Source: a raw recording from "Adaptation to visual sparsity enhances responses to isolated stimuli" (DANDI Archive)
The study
The authors image genetically targeted neurons of the motion-vision pathways in the optic lobe of living, head-fixed Drosophila by two-photon microscopy while the fly views light and dark patterns. They ask whether and how these neurons adapt to stimulus sparsity, that is, whether contrast changes are rare and isolated or dense.

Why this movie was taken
It is one of many recordings across cell types of the ON (brightening) and OFF (darkening) pathways, and was not chosen for what it shows. L5 lamina neurons (ON pathway) express the calcium sensor GCaMP6f (brighter when calcium rises; split driver R21A05AD, R31H09DBD) in a female 2-7 days old. One optical plane. Top: fluorescence. Bottom: difference from each pixel's median in the clip (grey none, white brighter, black dimmer). The clip is the first minute of a 15 min recording: 195 frames, each averaging 4 raw frames, about 0.31 s apart at the stated 13 frames/s (the file also gives a conflicting 3). Stimulus identity and times, and spatial scale, are not recorded. Images are background-subtracted and smoothed; large alignment jumps were undone in 7 raw frames. Bleaching and remaining motion are uncorrected: paired black and white edges may be tissue motion, whole-image jumps are not neural activity, speckle is photon noise, and faint stripes may be stray stimulus light.

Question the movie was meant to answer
Does calcium in L5 neurons change during visual stimulation, and if so when, where and in which direction?

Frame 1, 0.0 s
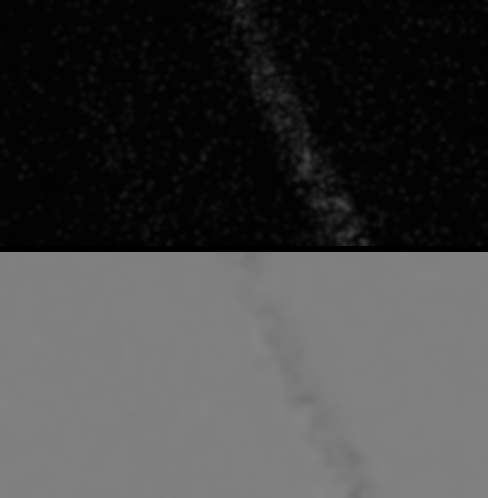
L5 neurons are columnar lamina cells, one per visual column. Each sends an axon into the medulla, with terminals in layers M1/M2 and M5, so neighbouring cells' terminals line up as a continuous sheet. The oblique labelled band is probably one such layer cut by the optical plane, though the layer cannot be confirmed here, and single columns are not clearly resolved.

From other work, L5 receives little direct photoreceptor input and is driven largely by L1. Light hyperpolarises L1 and reduces its glutamate release, which in the fly can inhibit targets through glutamate-gated chloride channels. L5 would then be disinhibited, depolarise and admit calcium through voltage-gated channels, signalling brightening to ON-pathway medulla cells. The experiment asks whether patterned light moves calcium in these terminals, and later whether the response depends on how sparse the contrast changes are.

At the start, GCaMP6f is dim along the whole band, and the difference panel shows it mildly below its clip median almost throughout. L5 calcium therefore appears lower than typical for this minute, fairly uniformly across columns, as if the cells were quiet or inhibited. A small tissue offset could contribute, and one frame cannot separate rest from active suppression.

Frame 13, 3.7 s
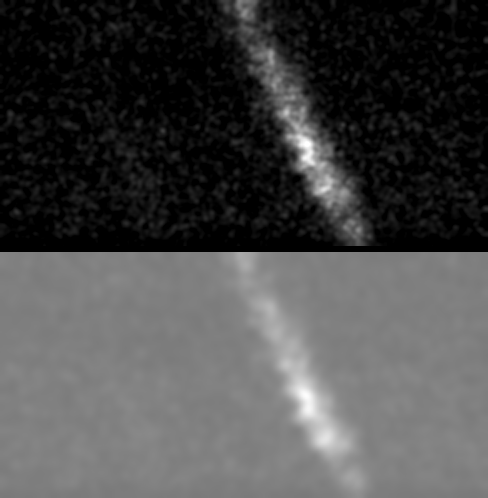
L5 terminals may have begun a strong calcium response here, but the jump cannot be read as purely neural. A weaker change came first. Over the first one to two seconds GCaMP6f rose modestly along the layer, and nearly threefold in the lowest terminals, which peaked near 1.5 s and relaxed by about 3 s. Stray-light noise stayed flat, so some columns were probably already responding mildly, and the dimness at the start was not a steady state, although a small tissue shift could contribute. Then, between 3.4 and 3.7 s, the whole labelled layer brightened several-fold, most strongly in a stretch partway along it, not in the lowest terminals.

The tissue around the layer became noisier in the same step, so extra stray stimulus light or a detection change may contribute. Yet the brightening follows the L5 layer, and the strongest stretch was not clearly brightest before, which a uniform gain change would not easily explain. If it is calcium, many columns were probably released together from L1-mediated inhibition by brightening, opening voltage-gated calcium channels, with some columns driven harder. Whether the rise outlasts this frame will help separate these readings.

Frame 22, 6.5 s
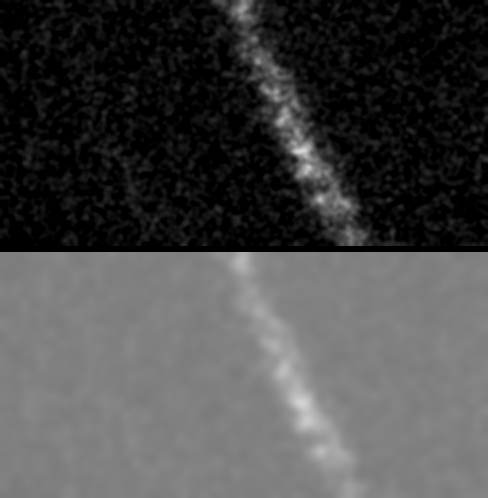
L5 terminals rise, recover and rise again, so the first jump now looks more like a repeatable calcium response than a one-off artefact. GCaMP6f peaks along the layer at about 4.0 s, falls towards its median by 5.5 s, peaks again at 5.8 s and has roughly halved by 6.5 s. The rises are quicker than the first decline, as expected if voltage-gated channels admit calcium quickly and clearance and GCaMP6f unbinding follow more slowly.

Background noise still broadly follows the signal, so stray light or gain may contribute. However, the layer dims steadily from 5.8 to 6.5 s while that noise stays high, and at 5.5 s the upper stretch is nearly back to median while the lowest terminals, which had begun to rise again slightly by 5.2 s in low noise, remain raised. A uniform artefact explains neither well.

Repeated brightening could be relieving L1's inhibition across many columns. The same stretch peaks both times, probably from stronger drive, higher expression or better focus there.

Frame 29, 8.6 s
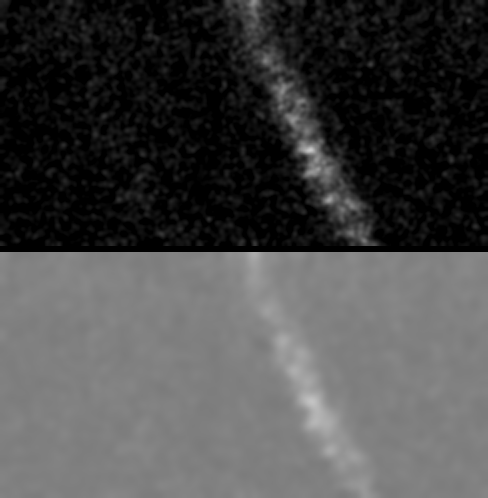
L5 terminals return almost to their median calcium by 7.4 s, then respond again: GCaMP6f rises steeply along the whole layer by 8.0 s and partly declines by 8.6 s. The same stretch leads again, so its advantage is stable, whether from expression, focus or drive.

The background noise probably reports stray stimulus light. At 6.8 s it drops sharply partway down the image, as if the light went off mid-scan, yet the L5 layer shows no matching step and stays bright just below that edge. Stray light or gain therefore explains little of the layer's signal, which is better read as calcium.

If so, calcium rises with light, begins falling while light persists, and continues falling in darkness. That fits brightening relieving L1's inhibition, with the early decline probably reflecting returning inhibition or channel inactivation. A slight sideways tissue shift at 8.6 s may exaggerate the latest drop locally, but the decline had already begun at 8.3 s.

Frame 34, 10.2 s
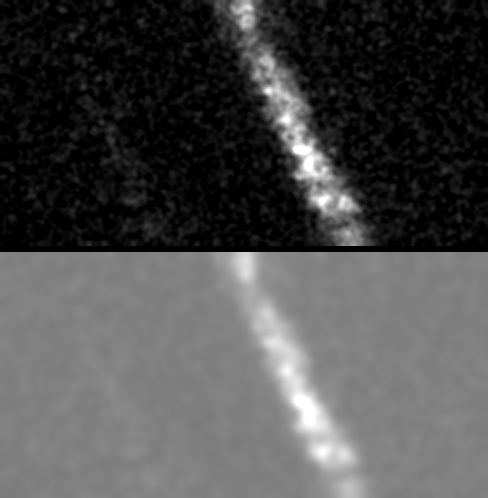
L5 terminals complete another cycle, finishing their recovery and then mounting a fresh calcium response. When the stray-light noise vanishes by 8.9 s, GCaMP6f in the layer falls markedly, then decays more slowly to near its median by 9.5 s. The strongest stretch keeps a visible excess through 9.2 s, so residual calcium, or calcium still bound to the sensor, outlasts the light there.

The noise returns by 9.8 s and the whole layer brightens with it. By 10.2 s the layer has brightened further although the noise has not, which fits calcium still accumulating better than an added light offset. The tissue shifts slightly sideways, but the layer brightens without a matching dark edge, so motion cannot explain the rise.

This repeat supports light-driven disinhibition through L1, with voltage-gated calcium entry outpacing clearance early in each bright phase. All imaged columns rise together, suggesting a stimulus that brightens much of their visual field, although its pattern is unknown.

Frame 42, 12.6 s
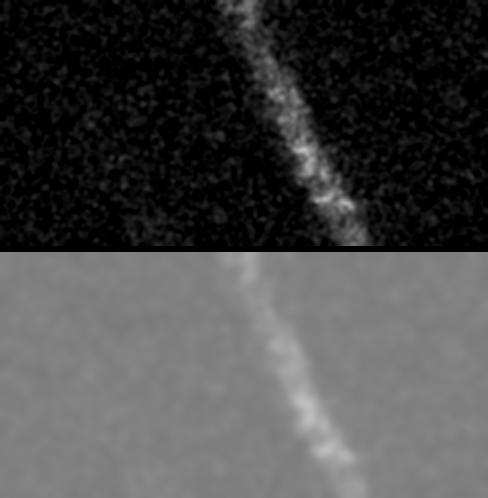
L5 terminals run through another full cycle, and the rhythm now looks regular: the four most recent calcium peaks, at about 5.8, 8.0, 10.2 and 12.0 s, come roughly 2 s apart. That spacing suggests periodic stimulation, perhaps alternating light and dark, rather than spontaneous activity.

Within each bright phase the response is transient. GCaMP6f has already dropped across the layer by 10.5 s, and again from 12.3 to 12.6 s, while the stray-light noise persists. L5 calcium therefore follows the brightening more than the sustained light, probably because L1's inhibition partly returns or calcium channels inactivate.

When the noise falls, calcium nearly recovers by 11.1 s, with a small residue in the strongest stretch, and reaches its median by 11.4 s. The noise is already rising slightly at 11.7 s while the layer remains dim, which weakly supports light preceding calcium. The 12.0 s peak is similar in height and pattern to the last, so no clear adaptation shows between these two cycles.

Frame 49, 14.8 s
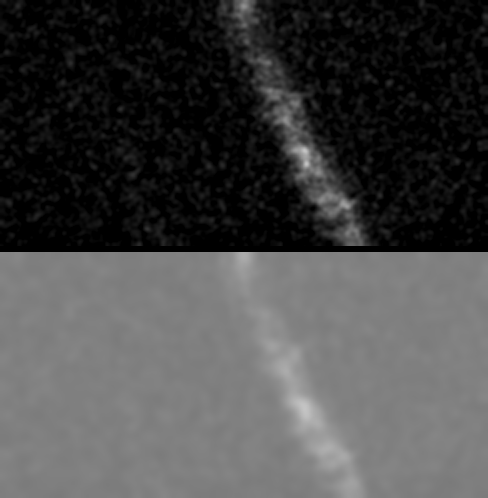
L5 terminals finish one calcium cycle and begin another, this time showing the decline within a bright phase more clearly. GCaMP6f falls as the stray-light noise cuts off partway down the image at 12.9 s, leaves only a weak excess in the strongest stretch at 13.2 s, and is at its median by 13.5 s. By 14.2 s the noise is back and the whole layer is strongly bright, about 2 s after the previous peak.

Calcium then falls at 14.5 and again at 14.8 s, while the noise changes little. L5 therefore loses much of its response during apparently continuing light, probably through returning L1 inhibition or calcium-channel inactivation, with clearance outpacing entry. The full recovery in the dark may reset this before the next brightening.

A much fainter band runs roughly parallel to the layer and brightens in its lower part at 14.2 s, by more than the stray light in the tissue beside it. It could be the other L5 arbor layer, but it is too dim to confirm.

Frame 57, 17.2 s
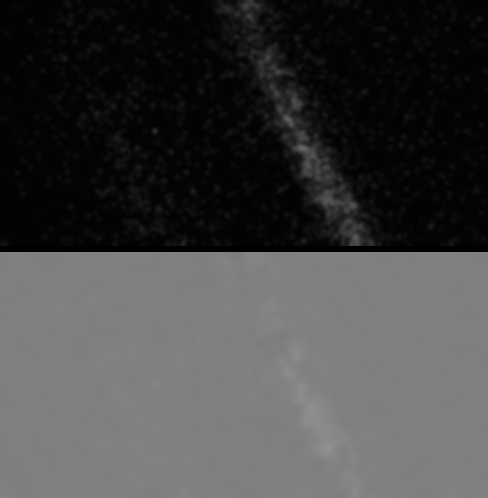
L5 terminals complete another calcium cycle with no obvious loss of strength. Once the stray-light noise drops at 15.1 s, only a modest GCaMP6f excess remains, and by 15.7 s the layer is at or slightly below its median, so clearance is essentially complete in the dark. With the noise back at 16.0 s, all imaged columns brighten together and climb further by 16.3 s without a matching rise in noise, consistent with calcium entry still outpacing clearance. This peak again comes about 2 s after the last, strengthening the case for a periodic stimulus.

Calcium is well down by 16.9 s, when noise persists mainly in the upper part of the image, suggesting light went off during that scan. By 17.2 s, a weak residue is left, chiefly in the strongest stretch.

The faint parallel band also brightens slightly at 16.0–16.3 s, in phase with the layer. That supports it being another L5 arbor layer, although its signal is too weak to be certain.

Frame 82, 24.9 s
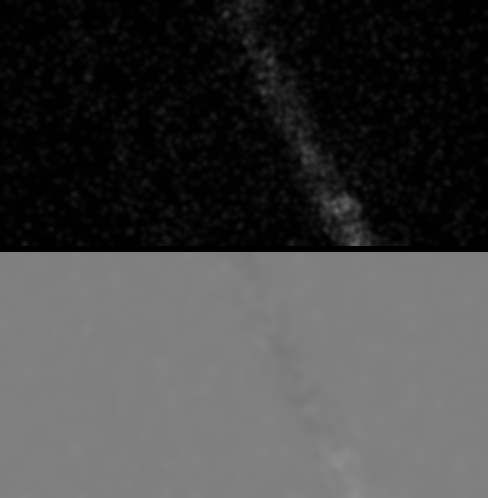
L5 terminals stop their roughly 2 s calcium rhythm and settle into a quiet state, then a small group near the lower end of the layer responds alone. By 18.5 s the residual GCaMP6f excess is gone, and the layer stays slightly below its median through 23.7 s. Had the cycle continued, 18.5 and 22.5 s should have fallen in bright phases, so the earlier peaks were probably stimulus-driven rather than intrinsic. The shallow deficit may be the resting level under L1's inhibition, although bleaching could contribute.

From 24.0 s a compact patch and its neighbouring terminals at that end brighten, roughly doubling their resting signal by 24.9 s, while most of the layer remains slightly dim. Stray-light noise creeps up weakly across the field over the same second. Uniform light or gain would not brighten one end alone. A smaller or patterned stimulus may be brightening only those columns' receptive fields, locally relieving L1's inhibition. The same end rose mildly near 1.5 s, so these columns may be easily recruited.

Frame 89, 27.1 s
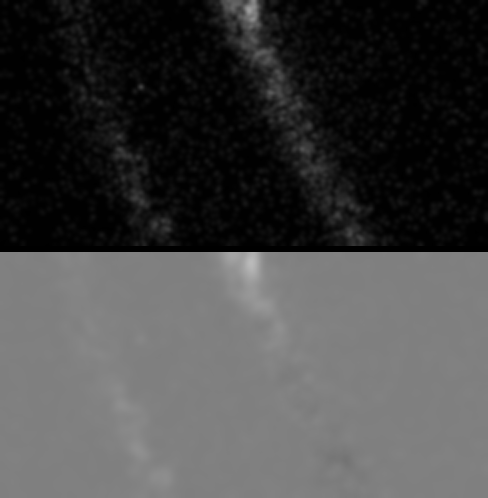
L5 terminals lose this local response within about a second, then a different group at the opposite end of the layer appears to respond. GCaMP6f at the lower end weakens through 25.2 and 25.5 s and is back at its median by 25.8 s, a course that resembles the earlier transients. The upper end shows only a faint excess at 26.5–26.8 s, then brightens steeply at 27.1 s, while the middle stays near median and the lower patch dips slightly below it. Successive local brightening of different receptive fields, each relieving L1's inhibition in its own columns, could produce this.

The parallel band also becomes clearer than in any earlier cycle, especially toward its lower end, while the main layer brightens at its upper end. If it is another arbor layer of the same cells, that offset is what obliquely running columns would give, and faint processes do slope between the two layers. Tissue moving through the focal plane could contribute, but the layer shows no sideways shift or general dimming here, so the newest rise is probably calcium.

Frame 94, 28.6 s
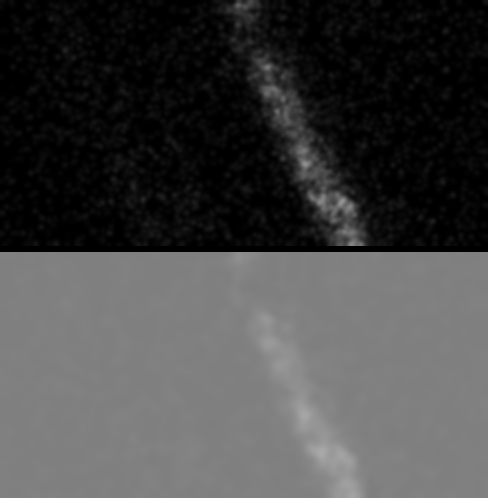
L5 terminals respond in sequence along the layer, so the rise at 27.1 s was probably the leading edge of a travelling calcium response rather than a separate local group. GCaMP6f brightens strongly from the upper end through most of the layer by 27.4 s and reaches the lower end by 27.7 s. At 28.0 s the lower terminals are brightest while the upper ones already decline. By 28.6 s a weakened excess persists mostly lower down.

Because neighbouring columns view neighbouring points in space, a bright edge crossing the visual field could relieve L1's inhibition column by column. Background noise, weakly raised since about 24 s, peaks near 28.3 s, as light spreading over the screen would predict. Each group rises within a few tenths of a second and decays more slowly. The delay is too long for line-scan timing within a frame.

The parallel band peaks at 27.4 s and fades by 28.0 s while the lower end of the layer is brightest. Its timing is closer to the upper half of the layer, which fits an arbor layer of the same cells joined by oblique columns, though a focus shift could add to its fading.

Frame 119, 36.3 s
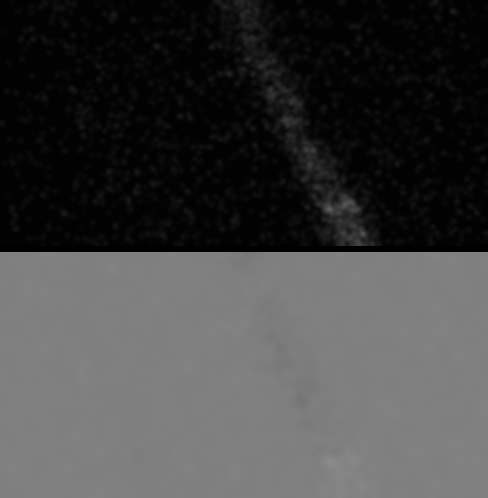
L5 terminals finish clearing the calcium from the travelling response, then stay quiet for several seconds before the lower end of the layer may begin to respond again. GCaMP6f is back at its median or slightly below it along the whole layer by 29.8 s, and sampled moments through 35.1 s show only a shallow deficit and small fluctuations. This resembles the earlier quiet period, so low calcium is probably L5's resting state when no brightening relieves L1's inhibition. The deficit partly reflects a median raised by the responses, while bleaching and slight sideways drift, which darkens one flank of the layer, could add to it.

At 36.3 s, a weak excess appears only in the lower terminals, near where the 24.9 s response occurred, while the middle and upper columns remain slightly dim. A brightening edge may be reaching those receptive fields first. The rise is small and seen once, and drift could contribute, so it is tentative until it grows or spreads.

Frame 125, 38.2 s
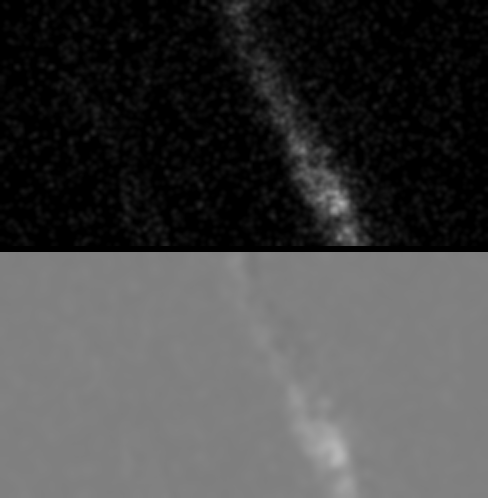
A small group of L5 terminals at the lower end of the layer mounts a full calcium response, so the faint rise at 36.3 s was its beginning. GCaMP6f climbs there through 36.9 s, peaks at 37.2 s and falls through 37.8 s, while most of the layer above stays near its median. This sharp border argues against a gain change or uniform light. The responding stretch resolves into two compact bright clumps, probably the terminals of one or a few columns each, whose receptive fields brightened and escaped L1's inhibition first.

By 38.2 s the lowest terminals have dimmed further, while the stretch just above them brightens. Calcium may therefore be spreading up the layer, opposite to the wave at 27–28 s, as expected if an edge crosses the visual field the other way. The layer also shifts sideways, leaving a faint dark flank, so this step remains tentative, although the shift alone does not readily explain the broader bright stretch.

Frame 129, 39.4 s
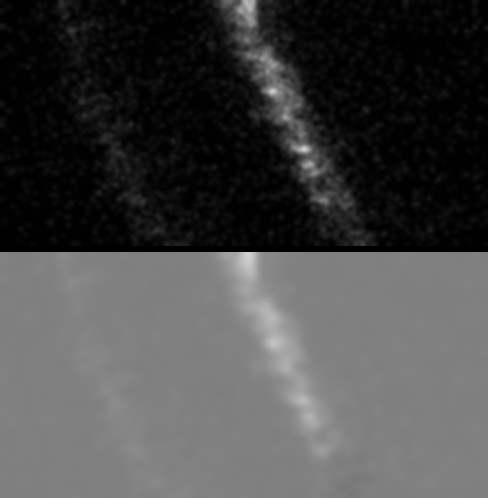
L5 terminals carry a calcium response along the layer from the lower end to the upper end, confirming the reversed wave suspected at 38.2 s. GCaMP6f surges in the lower and middle columns by 38.5 s, fills most of the layer by 38.8 s, and reaches full strength at the uppermost terminals by 39.1 s, when the lower ones are already fading. By 39.4 s the lowest columns are near median and the top retains the largest excess. The very lowest terminals, which peaked at 37.2 s, do not rise again with the wave. This crossing takes about a second, similar to the opposite wave at 27–28 s, so an edge probably swept the visual field the other way, relieving L1's inhibition column by column. Background noise barely follows, arguing against stray light.

The parallel band brightens in the same order, from its lower part at 38.8 s to much of its length by 39.1 s. That supports its reading as another L5 arbor layer, and its lag behind the lower columns of the main layer fits oblique columns. Compact bright clumps hold their positions during the decay, probably marking single columns' terminals.

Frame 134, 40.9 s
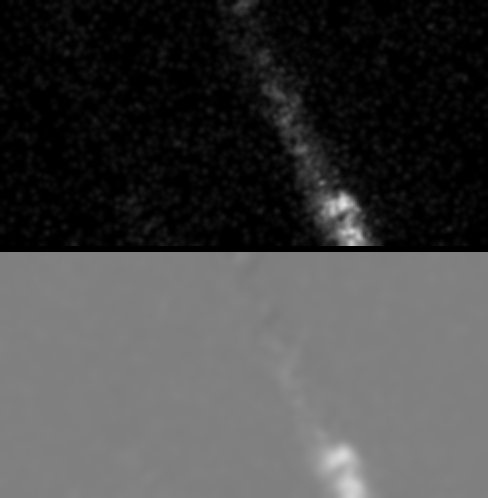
L5 terminals clear the calcium left by the travelling wave, and then only the lowest group responds again. GCaMP6f falls quickly through the upper and middle columns between 39.4 and 40.0 s and is near its median there by 40.3 s. The parallel band fades alongside, further supporting it as another L5 arbor layer.

The lowest terminals, already back near median, brighten at 40.3 s, climb steeply by 40.6 s and remain high at 40.9 s. The same two clumps responded at 37.2 s, so these are probably the same columns, able to refill with calcium soon after the wave passed them. Their border with the quiet columns stays sharp and nearly fixed over about 0.6 s, so this is not yet a travelling response. Brightening is probably confined to their receptive fields, locally lifting L1's inhibition, perhaps as a new edge enters. Background noise stays low, arguing against stray light.

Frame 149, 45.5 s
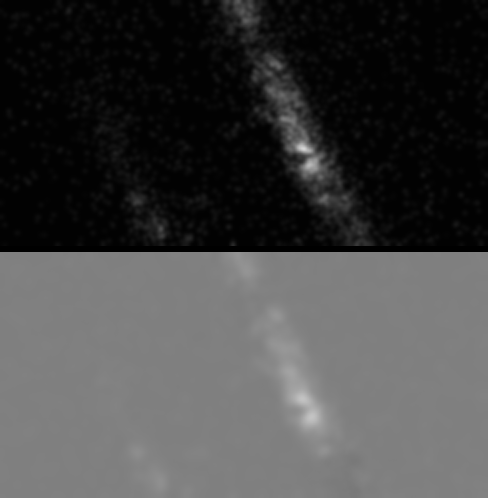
L5 terminals clear the local response at the lower end of the layer and fall quiet for several seconds; then a broad stretch of middle and upper columns responds while the lowest group stays out. By 41.8 s only a trace of excess GCaMP6f remains in the lowest terminals and none is seen above them, so that response probably stayed confined to those columns rather than starting a wave. The whole layer then sits slightly below its median from 42.5 to 44.9 s, the low-calcium state expected when nothing lifts L1's inhibition.

At 45.5 s calcium is raised from the top down to the lower middle, about threefold over median in the middle, where two compact clumps are strongest, and only about twofold at the top, while the lowest terminals remain near median or slightly dim. Unlike the wave at 27–28 s, this response is not led by the upper end. A brightening edge may be reaching the middle columns' receptive fields first, though one frame cannot show direction. The parallel band's lower part brightens too, with little background noise, again favouring a second L5 arbor layer.

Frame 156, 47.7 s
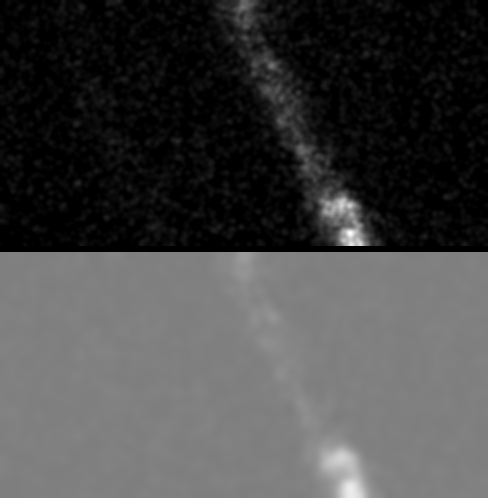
L5 terminals carry a strong calcium response mainly up the layer, and the lowest group then responds after the rest has faded. GCaMP6f rises sharply in the middle and lower-middle columns by 45.8 s, fills the upper-middle by 46.2 s, and peaks in the uppermost terminals at 46.8 s, when the middle is already falling. The response also spreads a short way down at first. An edge probably began among the middle columns' receptive fields, lifting L1's inhibition progressively. The parallel band brightens from its lower part upward too, again favouring a second L5 arbor layer.

By 47.4–47.7 s the two lowest clumps climb steeply while the other columns keep a small, fading excess. The upper of these clumps had already responded strongly in the wave at 45.8–46.2 s and nearly recovered, whereas the lowest had risen only moderately and now exceeds its wave peak. This echoes their separate response at 40.3–40.9 s, so their receptive fields probably brighten a second time, or mainly at a different time. Background noise has risen, but such a localised response is not explained by stray light.

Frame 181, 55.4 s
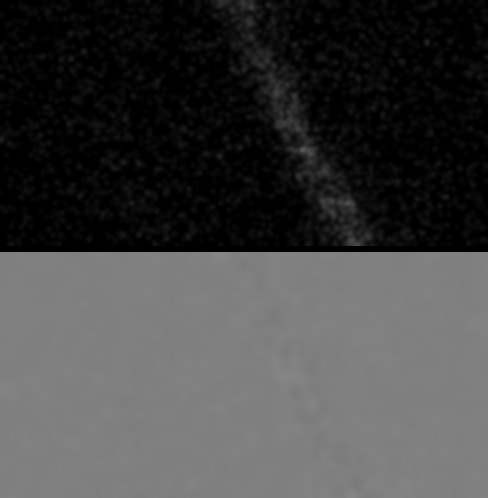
L5 terminals clear the local response at the lower end of the layer, rest, and then the same lowest group responds again, this time holding its calcium up for about two seconds. By 48.9 s only a trace of excess GCaMP6f remains there, and at 50.2 and 51.7 s the whole layer sits slightly below its median with little background noise, consistent with low resting calcium when no brightening lifts L1's inhibition.

The two lowest clumps begin to rise at 52.6 s, are bright by 52.9 s and stay at a similar level until about 54.5 s, with only a weak excess in the rest of the layer, mostly just above them. No wave crosses the layer meanwhile. The plateau is lower but longer than the earlier local peaks, so these columns were probably brightened gradually or repeatedly, or released from L1's inhibition only in part.

By 55.4 s all columns are near median although background noise, which rose slowly from 52.3 s, persists. If that noise reports light, L5 has again lost its response during continuing brightness, probably through returning inhibition or channel inactivation.

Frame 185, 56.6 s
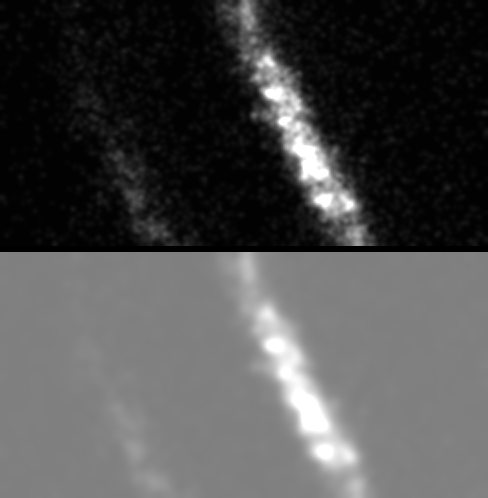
L5 terminals carry a new calcium wave from the upper end of the layer to the lower end, the same direction as at 27–28 s. From near median, GCaMP6f first rises in the uppermost terminals at 55.7 s, reaches the upper-middle columns by 56.0 s and the middle by 56.3 s. By 56.6 s the lower clumps are strongly bright, the lowest terminals have begun to rise and the top is already declining. Each group again rises within a few tenths of a second.

The parallel band brightens in the same order, faintly at its upper end first and later mainly lower down. Having now followed waves both ways, it is very probably another L5 arbor layer viewing the same columns.

A contrast edge probably swept across the columns' receptive fields, relieving L1's inhibition in turn. Background noise falls slightly rather than growing, which argues against stray light but does not fit a screen filling with brightness; a narrow bright bar or another moving pattern remains possible.

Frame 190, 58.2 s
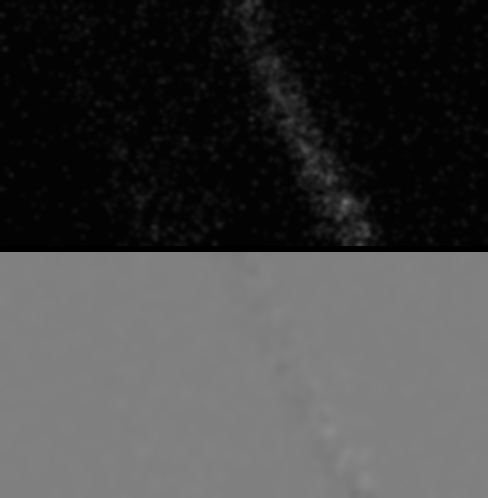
L5 terminals complete the downward wave and then clear its calcium along the whole layer. By 56.9 s the lower clumps and lowest terminals are the brightest part while the upper columns have already faded, so the response did reach the bottom of the imaged layer. GCaMP6f then drops sharply by 57.2 s and more slowly through 57.8 s. It is near its median by 58.2 s, when a faint dark flank probably reflects slight sideways drift. The parallel band fades over the same period, as expected for another arbor layer of the same cells.

The fast-then-slow decay probably combines returning L1 inhibition, which closes voltage-gated calcium channels, with calcium clearance and unbinding from GCaMP6f. Background speckle sinks to its dark level by about 57 s, so the light may have left the screen as calcium fell. It then stays flat while the layer dims further, so loss of stray light does not explain the decay.

The lowest terminals show no separate second response so far, unlike after the upward waves at 39 and 47 s. They instead responded alone for about two seconds before this wave began, so the timing of their separate response may depend on the stimulus direction or sequence.

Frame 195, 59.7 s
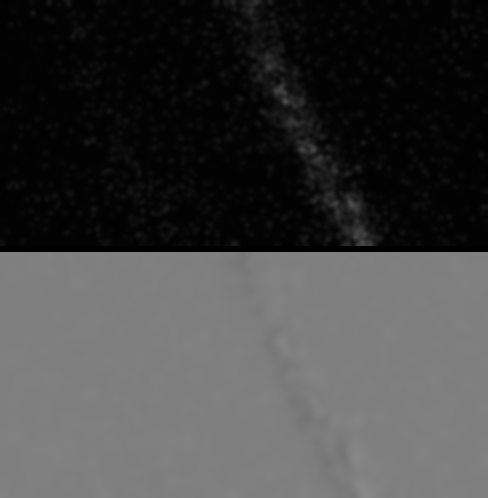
L5 terminals rest at low calcium after the downward wave, with no new response by the end of the minute. GCaMP6f stays near or slightly below its median along the layer, and the parallel band stays faint. The lowest clumps brighten slightly at 58.5 s, but only in one frame and with a dark flank beside the layer. Sideways tissue movement or noise therefore explains this better than calcium entry. The dark flank at 59.7 s likewise looks like a shift rather than active suppression.

The lowest columns have now stayed quiet for more than two seconds since their wave peak. They responded separately within about two seconds after the upward waves at 39 and 46 s, but before the downward waves at 27 and 56 s. This modestly supports their separate responses depending on stimulus direction or sequence. L1's inhibition has probably returned, keeping voltage-gated calcium channels mostly closed. Background speckle is at the same low level as in the earlier quiet periods, so the screen was probably dark, and low calcium here says nothing about how L5 responds to steady light.

